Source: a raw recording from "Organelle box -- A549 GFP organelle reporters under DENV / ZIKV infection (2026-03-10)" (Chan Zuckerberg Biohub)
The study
Live A549 human lung adenocarcinoma cells, each well carrying one GFP-tagged organelle marker, were imaged in 3D every 6 hours on a spinning-disk confocal in two uninfected wells, one Dengue-virus well and one Zika-virus well per marker. The collection allows organelle appearance to be compared across conditions.

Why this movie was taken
It is one field of uninfected control well A3, one of 31 control fields (wells A3 and B3) with this marker; nobody selected it for what it shows. Left: GFP-tagged ACTB (beta-actin), a marker for the actin cytoskeleton, as a maximum projection that may not span the whole cell depth, shown with gamma 0.7 and fixed contrast; the brightest parts can saturate. Right: label-free phase, one plane, reconstructed from brightfield. Scale 0.353 µm per pixel. Only four frames, at 0, 6, 12 and 18 h after the first; no virus was added to this well. Cells can move, divide or detach unseen between frames. There is no separate nuclear or infection channel, and no correction for bleaching, drift or focus. Fields of one well may overlap and are not independent replicates.

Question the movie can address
Without virus, what do the cells' number, arrangement, shape and GFP-actin signal look like over 18 h, as a baseline for the infected wells?

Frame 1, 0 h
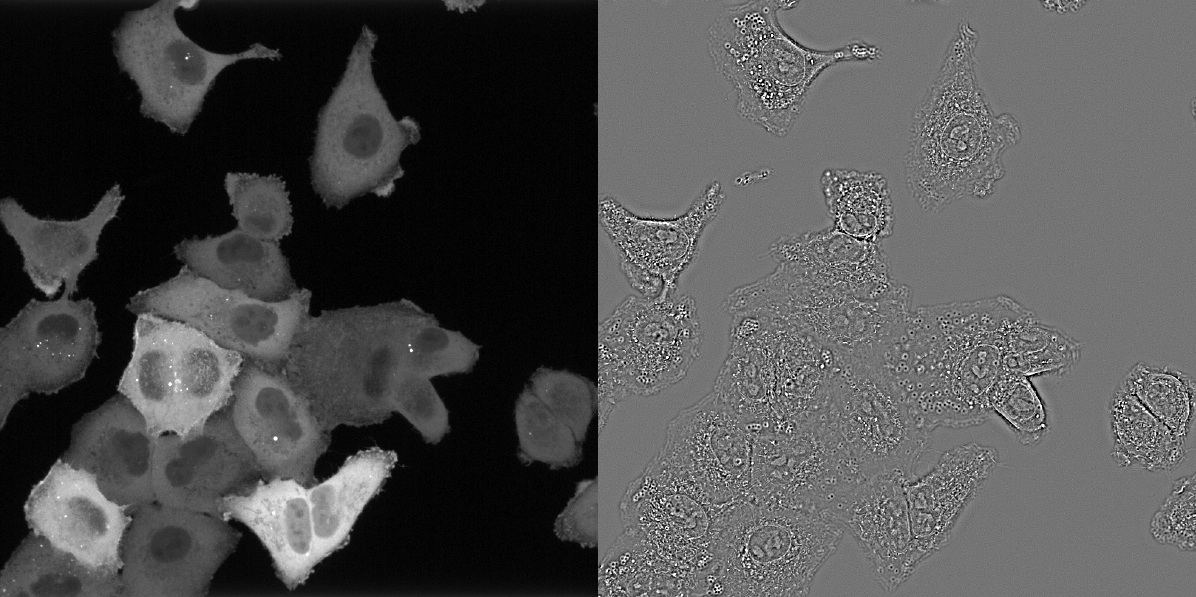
These A549 cells, epithelial cells from a lung adenocarcinoma, use actin to spread, crawl, hold their neighbours and divide. Beta-actin cycles between soluble monomers and filaments, and GFP-ACTB reports both pools. Filaments assembling at the membrane push edges outward, while myosin-bound bundles contract. With no virus added, the movie asks how far growth, migration and ordinary cell-to-cell variation change this picture over 18 h, as the baseline for the Dengue and Zika wells.

The population is subconfluent: a flat island of touching cells sits beside loners and small groups, with ample free substrate. Cells at free edges are spread or drawn into tapered, probably migratory shapes, with ruffled or finely spiked margins where GFP-actin is enriched. Most signal is a smooth cytoplasmic haze with few thick stress fibres, suggesting a large soluble pool, although the projection may miss basal filaments. Nuclei are dimmer, as expected from actin's active nuclear export. Brightness differs severalfold between neighbours, probably reflecting tagged-actin level and cell thickness more than filament content. Scattered bright puncta, some near nuclei, could be actin patches, vesicle-associated actin or aggregates.

Close pairs split by a straight border look like recent sisters, and one bright island cell appears to hold two nuclei. No cell is clearly in mitosis.

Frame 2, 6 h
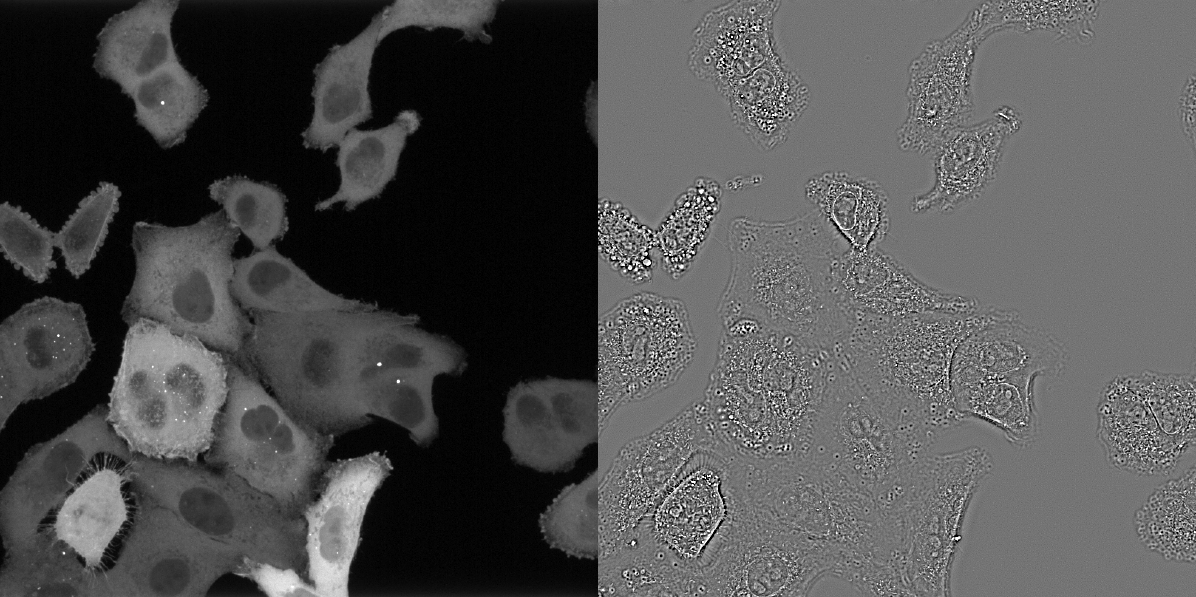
Proliferation and migration carry on without virus. The bright cell at the island's lower edge has pulled into a compact body, leaving radial actin-rich retraction fibres attached around it, and its nuclear shadow has largely gone. A thin dim band about 11 µm long crosses the body, as a metaphase plate excluding GFP-ACTB would. This suggests mitotic rounding: cortical actomyosin tension rises while nuclear breakdown lets GFP-ACTB mix throughout. Interphase cells that lose adhesion can also round up on retraction fibres [PMC10165398], and no chromosomes are labelled, so mitosis is probable rather than shown.

Three loners have each given way to two cells, probably through division, although arrivals could have gone unseen. The tapered one beside the island is replaced by two thick, bleb-edged cells joined by a narrow bridge, as in late cytokinesis. The one above it has become a two-nucleus pair covering much the same area. The large loner across the free space is now two smaller cells of matching GFP-actin level, one of them touching a cell that has entered the field.

Crawling rearranges the rest: the bright sister pair is drawing apart, and an upper island cell has spread into free space. The small pair at the far edge stays together, its nuclei now dimmer against the cytoplasm, probably because the cells are flattening. The bright "binucleate" cell, still ruffled and undivided, now shows three nuclear profiles, so it is probably multinucleate or has a lobed nucleus rather than simply two nuclei.

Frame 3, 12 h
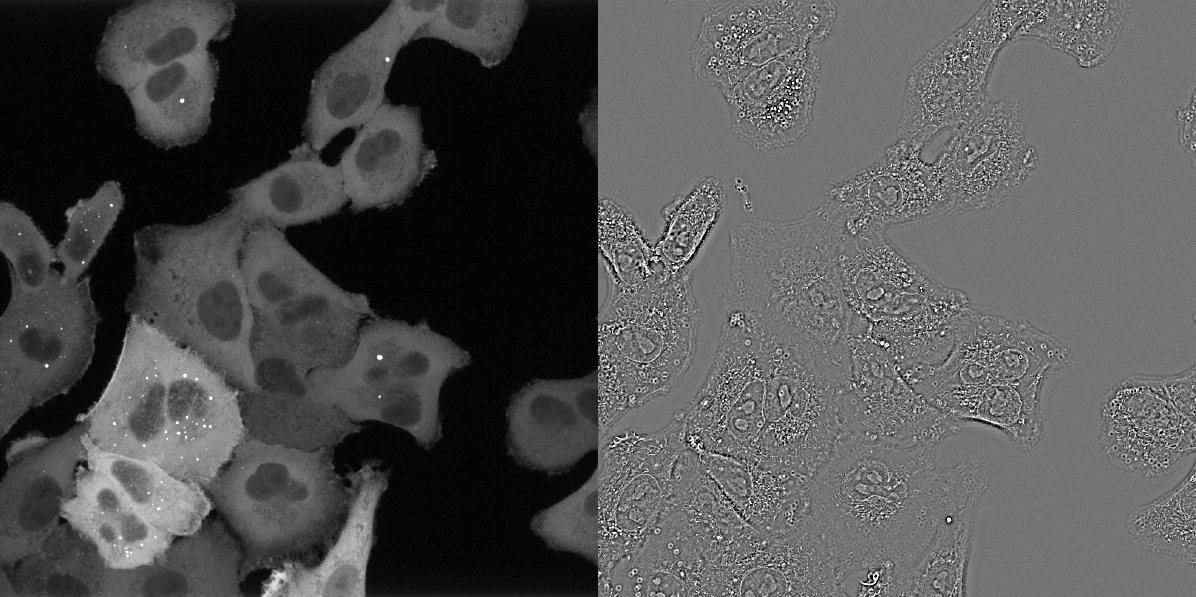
The compact cell has almost certainly divided, which strengthens the mitotic reading. Two equally bright cells now lie where it stood, pressed along a straight border, with flattened bodies and dim nuclei again. They have probably relaxed cortical tension and re-spread over ground marked by the retraction fibres, which in other cells guide daughters back over the mother's footprint [PMC7614879]. One sister has a single elongated nucleus, but the other shows three nuclear profiles, suggesting faulty chromosome segregation or a lobed nucleus.

A second division probably passed unseen. The broad, dim, single-nucleus cell in the island's middle is replaced by two similarly dim cells, one partly overlapped by a brighter neighbour, although a dim neighbour crawling in could also explain one of them.

The bright multinucleate cell has spread without dividing. Along its free side, ruffles have given way to a concave, actin-lined edge, probably a contractile arc between adhesions. Its profiles now read as two lobed masses, favouring nuclear lobing or overlap, and its bright puncta have multiplied, from about 12 to 30.

Elsewhere, the bleb-edged pair is smoother but still close together, and now touches the cell below. The small cell at the island's top has spread and moved outward, linking the two cells that replaced the large loner to the island, while the bright lower cell has narrowed into a tail. This remodelling is uninfected baseline.

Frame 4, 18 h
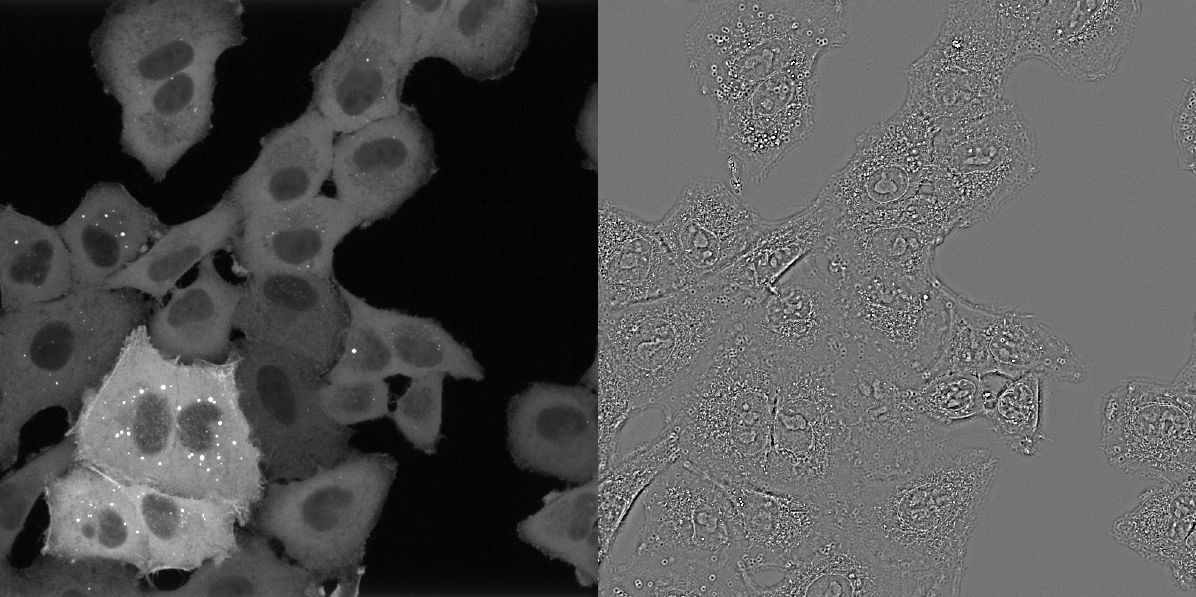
Division and spreading are making the island more crowded and continuous without virus. Where one broad upper island cell lay, two smaller, similarly bright cells now sit beside a narrow gap. At the free edge, the tightly joined two-cell group, which held three nuclear profiles, has given way to four small cells, two of them joined by fine strands. Both changes probably reflect divisions missed between frames, although migration could contribute. The former bleb-edged pair has flattened and joined the island. The tailed bright cell has largely left its place, and its neighbour has extended into the space; exit and detachment cannot be separated.

The bright sisters have spread further. One now shows one main nucleus plus a small satellite, which keeps a micronucleus from faulty segregation plausible. The cell above has spread to about 2,500 µm² and still has two large nuclei, one notched. A faint seam between them leaves open two tightly pressed cells. Its actin line persists along one side, but a spiky, actin-rich fringe now extends beyond it, as if protrusion had resumed past the old contractile edge. Its puncta are both larger and somewhat more numerous (about 37, against 30 six hours earlier), so merging alone cannot explain them and material is probably still accumulating. Nuclear irregularity, actin puncta and edge remodelling therefore belong to the uninfected baseline.

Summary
Beta-actin cycles between monomers and filaments. Its assembly and myosin-driven contraction power spreading, crawling, cell contacts and division, and these uninfected A549 cells keep using it that way for 18 h. At 0 h a subconfluent island sits beside loners, with mostly diffuse GFP-ACTB and actin-enriched ruffled or spiky margins. At 6 h one bright cell is compact and tethered by actin-rich retraction fibres, with a dim plate-like band, probably rounded for mitosis. Three loners have each become two cells, one set bleb-edged and joined by a narrow bridge, probably late daughters. By 12 h two equally bright cells occupy the compact cell's site, supporting division and re-spreading; a broad dim island cell is probably two; and a small cell bridges the gap between loners and island. By 18 h the sisters have spread further, two free-edge cells have become four, the upper island has gained small cells, and the former bleb-edged pair has joined it. One bright multinucleate or lobed-nucleus cell nearly doubles its spread area, going from ruffled to arc-edged to spiky beyond its persisting actin line, while its puncta grow more numerous and larger.

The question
The movie answers this partly. Cell number rises roughly from the mid-twenties to about thirty counting edge cells, but entry, exit and loss are uncounted. Cells cover about 45% of the field at 0 h and 63% at 18 h, as an island with loners becomes a more continuous network with free substrate remaining. Most cells stay flat or tapered; compact or blebbed shapes are transient, clearest at 6 h. GFP-actin stays mainly diffuse with dimmer nuclei and varies severalfold between cells. Its typical level within cells falls only about 9%, which thinner spreading or slight bleaching could explain. Puncta, ruffling and irregular nuclei occur without virus. Two other control fields, one from each well, also become more covered, keep a nearly steady typical signal, and contain rounding or dividing cells and irregular nuclei. Three fields and four frames still cannot give division rates or true well-to-well variation.

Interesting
1. Bright puncta in the multinucleate cell go from about 13 to 37, nearly all of the rise after 6 h, and become larger by 18 h; they also become evident in its bright neighbours. High tagged-actin load might promote aggregation, but dimmer cells carry puncta too, and endosomal actin or autofluorescent lysosomes remain possible. Confidence in the cause is low. Phalloidin and lysosome co-staining, plus untagged controls, would test this.

2. One daughter of the compact cell shows three nuclear profiles at 12 h, then one main nucleus with a small satellite at 18 h. Missegregated chromosomes may have formed micronuclei, some later merging or overlapping. I am moderately sure the nucleus is abnormal, but unsure why. DNA and lamin labels with imaging every few minutes would decide.

3. Phase images show refractile vesicles crowding some cells, such as the upper loner and the pair that replaced it, while neighbours have few. They could be lipid droplets, lamellar-body-like organelles or vacuoles. A549 cells accumulate lipid droplets and, after weeks in culture, multilamellar bodies [PMC5085087]. The unevenness is clear, but the identity is a guess. Neutral-lipid and lysosome dyes would distinguish them, which matters because dengue and Zika viruses are known to manipulate host lipid droplets [PMC7662613].

